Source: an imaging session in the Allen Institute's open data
# A spout driven by a chorus: shared bursts in mouse motor cortex during single-neuron conditioning

A thirsty mouse could pull a water spout towards its mouth by activating one neuron in its motor cortex. The task is meant to single out a cell. In this session the chosen cell was the least individual of the 24 recorded: it rose and fell with its neighbours more closely than any other did. In effect, the spout was wired to a signal that most of these cells shared.

That network changed about halfway through, in an unexpected way. It produced no more activity than before, but gathered the same amount into longer bouts that came as the spout drew near. An earlier jump in success, which looks like textbook learning, owed much to the image becoming brighter. And when the mouse began to lick, the chorus split: a third of the cells were suppressed while several others came on, one of them strongly.

## The circuit and the task

The cells lay 150 µm deep in primary motor cortex, in upper layer 2/3. Neurons in this layer excite one another, receive sensory and thalamic input, and drive the deeper cells that send commands out of the cortex. A brain-computer interface gives one of them, the conditioned neuron, a direct effect on the world. Earlier work with this task found that mice improve within tens of trials, and that the change is sparse: the conditioned neuron gains activity while most neighbours do not (Daie et al., 2026, a bioRxiv preprint).

The mouse was a three-month-old male carrying a Cas9 transgene. Its records name no gene edit, indicator, cell type or day of training. Two-photon imaging followed the hand-picked cells 58 times a second, through 104 seconds of rest and 32 minutes of task. Activity is given here as fluorescence in percent above each cell's own baseline, a slow and indirect measure of firing.

Each trial began with a tone. Whenever the conditioned neuron's fluorescence exceeded a fixed threshold, the spout advanced at a speed proportional to the excess, with a delay of about 40 ms. If it covered 7 mm within 10 seconds, a lick released water. Licks registered only when the tongue touched the spout. About four seconds separated trials, and after a hit the next one waited for the conditioned neuron to fall quiet.

The mouse succeeded on 115 of 165 trials. The experimenter twice lowered the gain, the spout's speed for a given signal: by 55% during trial 13 and by a further 15% at trial 91. Below, "first half" means trials 13–90 and "second half" means trials 91–165.

## One shared signal moves the spout

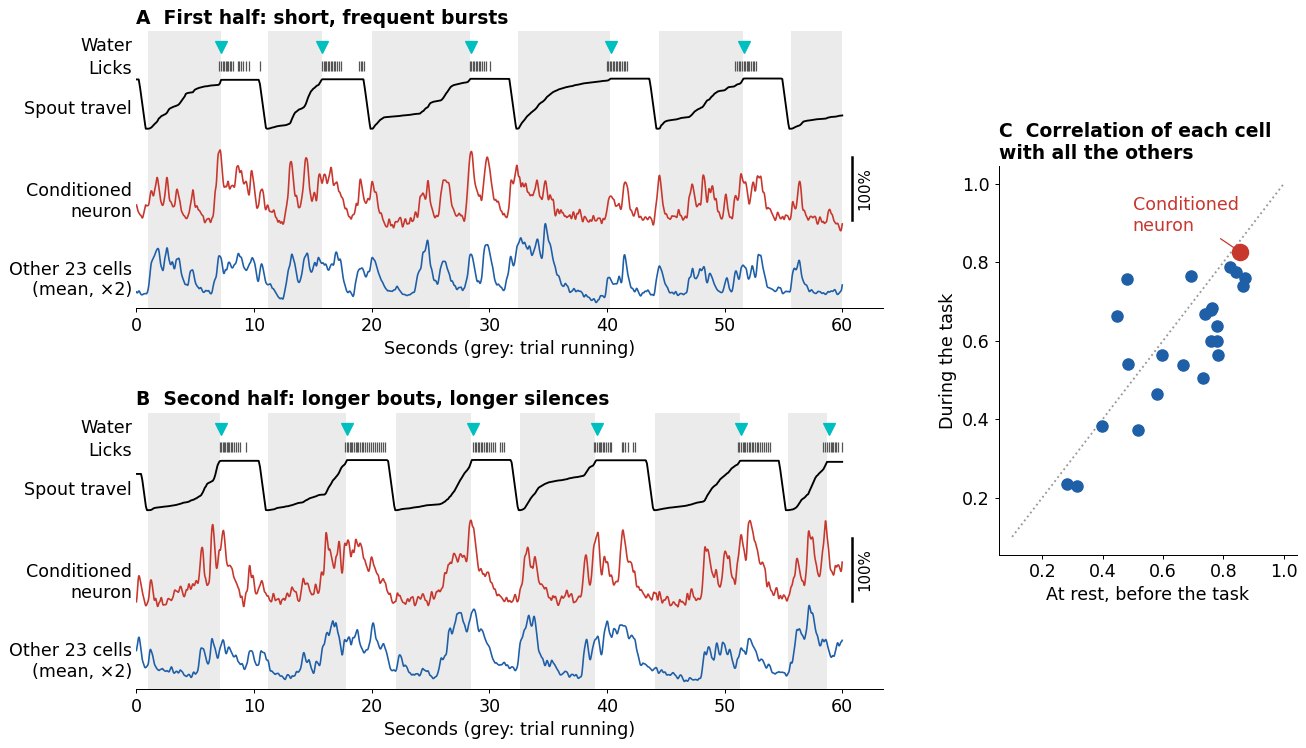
The cells were active together, in bursts that typically lasted under a second and came about 20 times a minute (panels A and B). Nearly every pair was positively correlated, with a median of 0.39. The conditioned neuron's correlation with the mean of the others was 0.83, the highest of all, against 0.62 for the median cell (panel C). Its neighbours predicted 77% of its variance in held-out stretches of the session. Shared bursts filled 29% of trial time and supplied 64% of the drive to the spout.

The bond was there before the day's task began. The correlation was already 0.85 at rest, and cells that followed the group at rest tended to follow it during the task (correlation across cells, 0.76).

Measured brain movement accounted for only 6–7% of the variance, and allowing for it left the bond intact. Light from surrounding axons and dendrites is a harder rival, because it was not measured and must inflate these correlations. It is unlikely to be everything. The shared signal was four times larger in the conditioned neuron than in the four least active cells, which may be mostly background. Subtracting their signal lowered its correlation to 0.67, still the highest.

Cortex is known to contain "choristers", which follow the population, and "soloists", which do not (Okun et al., 2015). This neuron is a chorister, probably because it draws heavily on the same inputs as its neighbours. Those inputs might report fidgeting or arousal, neither of which could be assessed here. Movement is not a safe assumption, since in the deep layers of rat motor cortex the choristers were the cells least tied to body movement (Kells et al., 2019).

## The early improvement was probably partly optical

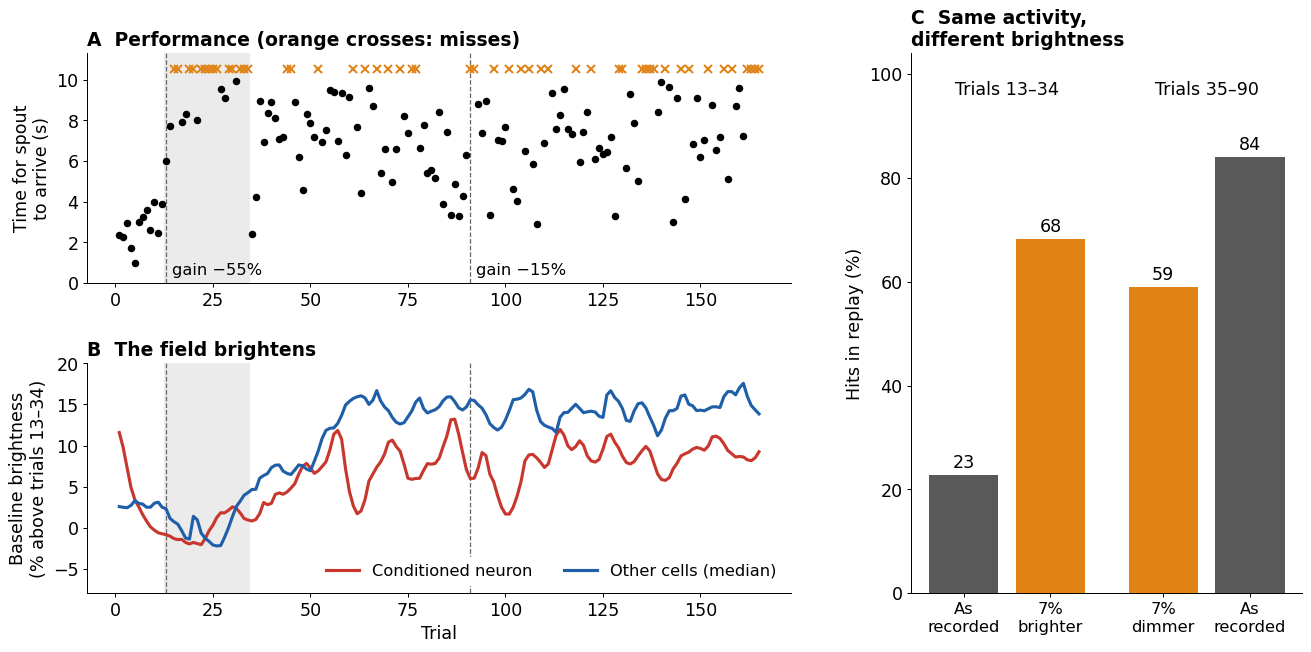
At the generous starting gain the mouse won its first 12 trials, typically in under three seconds. After the first cut it won only 8 of 22 (36%). Then, at the same gain, it won 46 of the next 56 (82%; panel A). This resembles the rapid learning reported for the task.

But the conditioned neuron's baseline, which had dimmed by about 11% over the opening trials, brightened again by 7% between those two stretches (panel B). Its neighbours brightened by a median of 12%, and one by 67%. So widespread and uneven a change points to the light path, perhaps a clearing obstruction, more than to firing. It mattered because the threshold sat just above the neuron's baseline. Even while the network was quiet, the spout crept forward at 0.18 mm per second in the poor stretch and 0.29 in the good one. Success required an average of 0.7.

Replaying the recorded fluorescence through the task's rule, which reproduces 160 of the 165 outcomes, shows the size of the effect (panel C). Making the poor stretch 7% brighter lifts its replayed success from 23% to 68%. (The replay scores three fewer hits there than the mouse did.) Dimming the good stretch lowers it from 84% to 59%. By these two estimates, brightness explains between two-fifths and three-quarters of the gap.

Some real improvement may remain. The recovery at trial 35 was more abrupt than the brightening, and the neuron's activity during trials rose from 21% to 27%, though not reliably (p = 0.07). Yet little skill was needed. Its brief spell of resting activity, recorded before the first trial and scaled to the brightness of the good stretch, would have won 70% of trials.

## The circuit changes its timing, not its total

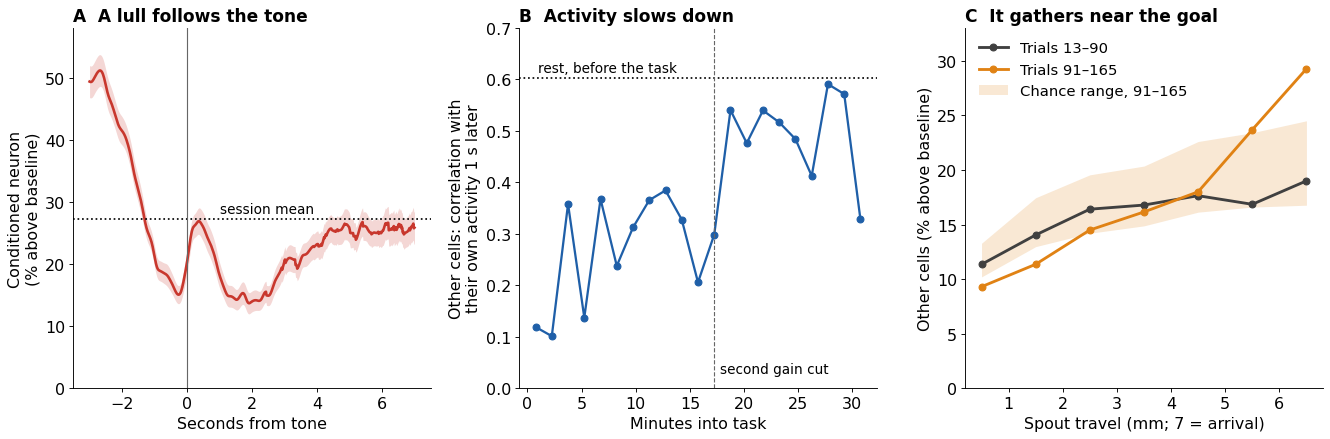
**A lull follows the tone.** A neuron serving the task might be expected to switch on at the tone and stay on. Instead the cells gave a brief rise, peaking at 0.2 seconds, and then fell into a lull (panel A). From 1.3 to 2.4 seconds after the tone, 23 of the 24 cells were reliably less active than at random moments, and 19 were below even their level away from licking. The conditioned neuron stood at 14%, against 27% over the session and 19% away from licking, and needed until about four seconds to recover. The lull was equally deep in both halves.

The neuron was already low just before the tone, as the task required after a hit. But the lull also followed misses without any licking, when the neighbours fell from 17% before the tone to 12% after it (p = 0.006). So it is not just an aftermath of drinking or of the waiting rule.

The conditioned neuron was more active between trials (38%) than during them (22%), mainly because that was when the mouse licked. Away from licking the figures were 22% and 19%. Trials begun at random moments would have brought the spout in no later, in a median of 7.6 seconds against 8.4, partly by catching activity around licking. Beyond its brief rise, the neuron showed no sign of treating the tone as a command.

My guess is that the mouse holds still and waits once the spout has withdrawn and the tone has sounded, removing the input that drives the bursts. Active suppression is also possible. In a delayed-licking task, a cue briefly reduces activity in orofacial cortex and helps prevent premature licks (Esmaeili et al., 2021). Here withdrawal and tone came too close together to tell which mattered.

**Halfway through, the bursts lengthen and move towards the goal.** Mean activity was the same in both halves: about 27% in the conditioned neuron and 17% in the others. Its arrangement was not. Bursts became rarer, from 22 to 18 a minute, and the share of burst time spent in bouts longer than two seconds rose from 30% to 55%. The network's correlation with itself one second later rose from 0.29 to 0.51, continuing a climb from 0.11 in the first 12 trials (panel B). Of the 24 cells, 22 slowed in this way. The slowing was much weaker away from licking (0.25 to 0.34).

The long bouts came when the spout was close (panel C). Some such link is automatic, since activity is what brings the spout in. In the first half, the neighbours' activity over the last millimetre was 19%, just what randomly started trials give. In the second it was 29%, beyond the chance range of 17–25%. The rise preceded tongue contact, though perhaps not licks that fell short, and it appeared equally in cells whose brightness had changed little.

In the final second before the spout arrived, the conditioned neuron's activity rose from 45% in the first half to 63% in the second. Taken alone, that would look like a trained cell. But randomly started trials give a rise from 47% to 57%, so about half of it follows automatically from the lower gain and the reshaped bursts. And 23 of the 24 cells moved the same way, 15 of them reliably. The conditioned neuron's increase was the second largest in absolute size and only the ninth in proportion.

Its neighbours predicted about three-fifths of that increase. The remainder (p = 0.006) came largely from a sharper peak as licking began, and was not reliable in the second before the first lick (p = 0.12). Among these hand-picked cells the change was broad, unlike the sparse change that Daie and colleagues found across hundreds.

One possible mechanism is a loop through the outside world. The approaching spout brushes the whiskers, arouses the mouse or prompts it to reach with its tongue. This excites the network, and the network pulls the spout closer still. Whether that counts as learning is open. The shift fell near the second gain cut, but by some measures it began about ten trials earlier, during a run of 13 straight hits. Success did not improve (69% in the first half, 65% at the lower gain of the second).

The slower rhythm also approached that of rest, where the one-second correlation was 0.60, although that figure leans on one long bout. Mice are known to switch between minutes-long states of engagement that track arousal (Hulsey et al., 2024). A calmer, partly sated mouse that stirs only when water is near would produce much the same picture.

## Licking splits the chorus

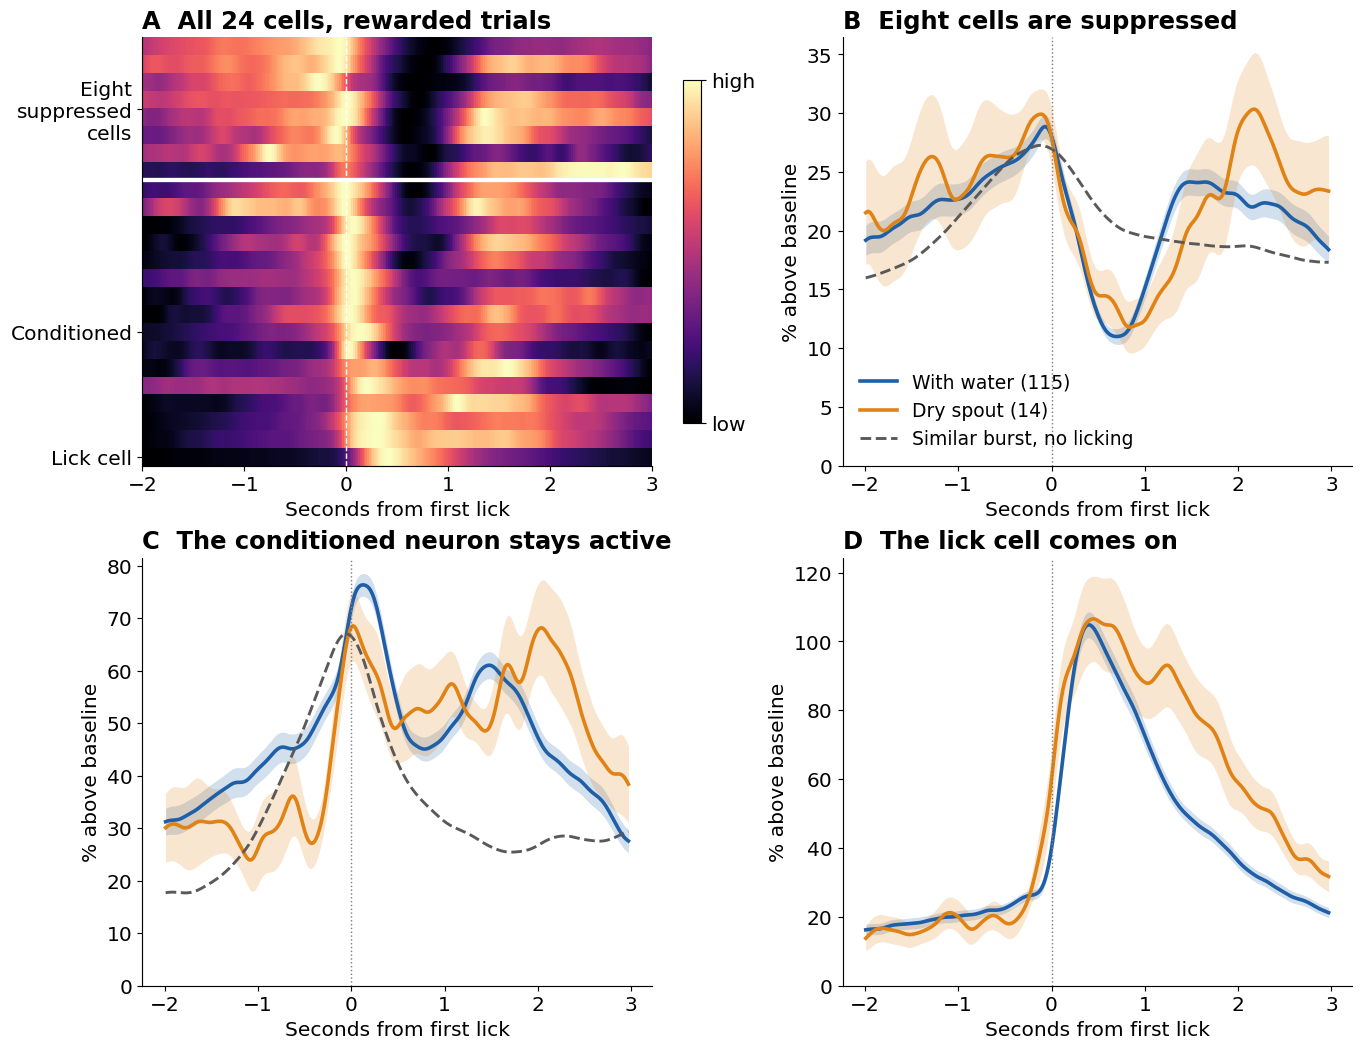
The network peaked as the tongue first touched the spout, a median of 0.28 seconds before water came. Then 16 of the 24 cells dipped and rebounded (panel A). Any burst fades, however, and only eight were clearly suppressed (panel B). Their activity fell from 27% to 11% about three-quarters of a second after first contact, whereas similar bursts without licking faded only to 20%. The fall occurred on 96% of rewarded trials, while the mouse was licking 7.5 times a second.

The conditioned neuron was not among the eight (panel C). It dropped from 69% to 46%, but stayed above the 35% left by an ordinary burst and far above its session mean.

Water was not required for the suppression. On 14 missed trials the spout stopped just short of its goal and the mouse licked it dry. The same eight cells fell almost as far, to 13%, again below an ordinary fade (p = 0.003). The pattern of change across all cells closely matched that with water (correlation 0.89). The suppression therefore belongs mainly to the start of licking. The rebound on rewarded trials kept time with the water instead. It peaked about 1.4 seconds after delivery, even on the ten trials when water came about a second after the first lick.

Five cells rose above their earlier level during licking, one far more than the rest (panel D). This lick cell jumped from 20% to 100%, reaching half its peak 0.14 seconds after first contact. It responded just as strongly to a dry spout (102%), so it does not signal reward. Its response was actually shorter with water: about 1.5 seconds into a bout it had fallen to 49% with water but still stood at 82% without (p = 0.002). When the mouse resumed licking after a drink, the cell reached only 35%. It seems to follow licking in search of water more than licking as such, although that reading rests on one cell and few dry bouts.

The split suggests competition. The neurons engaged by licking may suppress others through local inhibitory cells, or the mouse may simply stop other movements as it begins to lick. Licking can also shift the brain out of focus. That cannot be excluded, since the brain's position was sampled only once a second. But it shifted by under a micrometre on average during the dip, and the cells recovered while licking continued at 5.5 times a second.

## What stays fixed, and what carries over

**The cells keep their relationships.** They do not form a long sequence that spans the trial. In the second on either side of the first lick, 16 of the 24 peaked within 0.15 seconds of contact. Two led it, by 0.3 and 0.8 seconds, and six followed, among them the lick cell at 0.4 seconds. Within the shared bursts, every cell kept within about 0.1 seconds of the group. The conditioned neuron was within 0.02 seconds of it, so it did not lead its neighbours.

The pattern of which pairs were active together survived the mid-session shift (correlation between halves, 0.91). So did the order of these early peaks (rank correlation 0.79), though not if the later rebound could count as a cell's peak (about 0.2). Individual time courses around licking did change somewhat, with a median correlation of 0.73 between halves against 0.88 between alternate trials. The lick cell's hardly changed at all (0.99). The simplest explanation is stable connections receiving a differently timed common input, although shared background light and fixed differences in calcium handling could contribute.

**What lingers after a trial follows licking more than success.** The mouse won 70% of trials after a hit and 61% after a miss, no reliable difference. Just before the tone, most cells were more active after a miss. This is probably imposed by the task, which waited for the conditioned neuron to fall quiet only after hits. Two to three seconds after the outcome, before that rule applied, the conditioned neuron averaged 32% either way. But that average hides two kinds of miss: it stood at 58% when the mouse had licked the dry spout and 24% when it had not. Its response at the start of the next trial did not differ reliably between hits and misses.

The largest difference between outcomes, picked out after the fact, was in one of the two cells least tied to the group (correlation 0.24). In that same window this soloist stood at 21% after misses and 9% after hits (p = 0.007). The difference carried into the next trial (15% against 9%), mostly in the second half, and was gone four seconds after the tone.

It looks like a failure signal, but it appeared only after the 36 misses without licking (26%). After the 14 misses with licking the cell stood at 11%, as low as after water (p = 0.006 between the two kinds of miss). The soloist is one of the eight cells suppressed at the first lick, and licking, or the nearby spout, probably holds it down for several seconds.

## What the session suggests

In this one mouse, the cells sampled from upper motor cortex behaved largely as a unit. They fell quiet soon after a trial began and burst together as the spout came in, then parted ways when licking started. Individual signals were clearest in a lick cell and a soloist, which followed licking in opposite directions. Neither was wired to the spout.

My interpretation is that conditioning a chorister gives the brain little reason to find that particular cell. Anything that stirs the network earns water, and here ordinary resting bursts were nearly enough. What changed over half an hour was the timing of the shared activity, while its amount and each cell's place in it stayed much the same. Conditioning a soloist in the same field, with the body and pupil tracked, would test whether this circuit changes single cells when it has to.

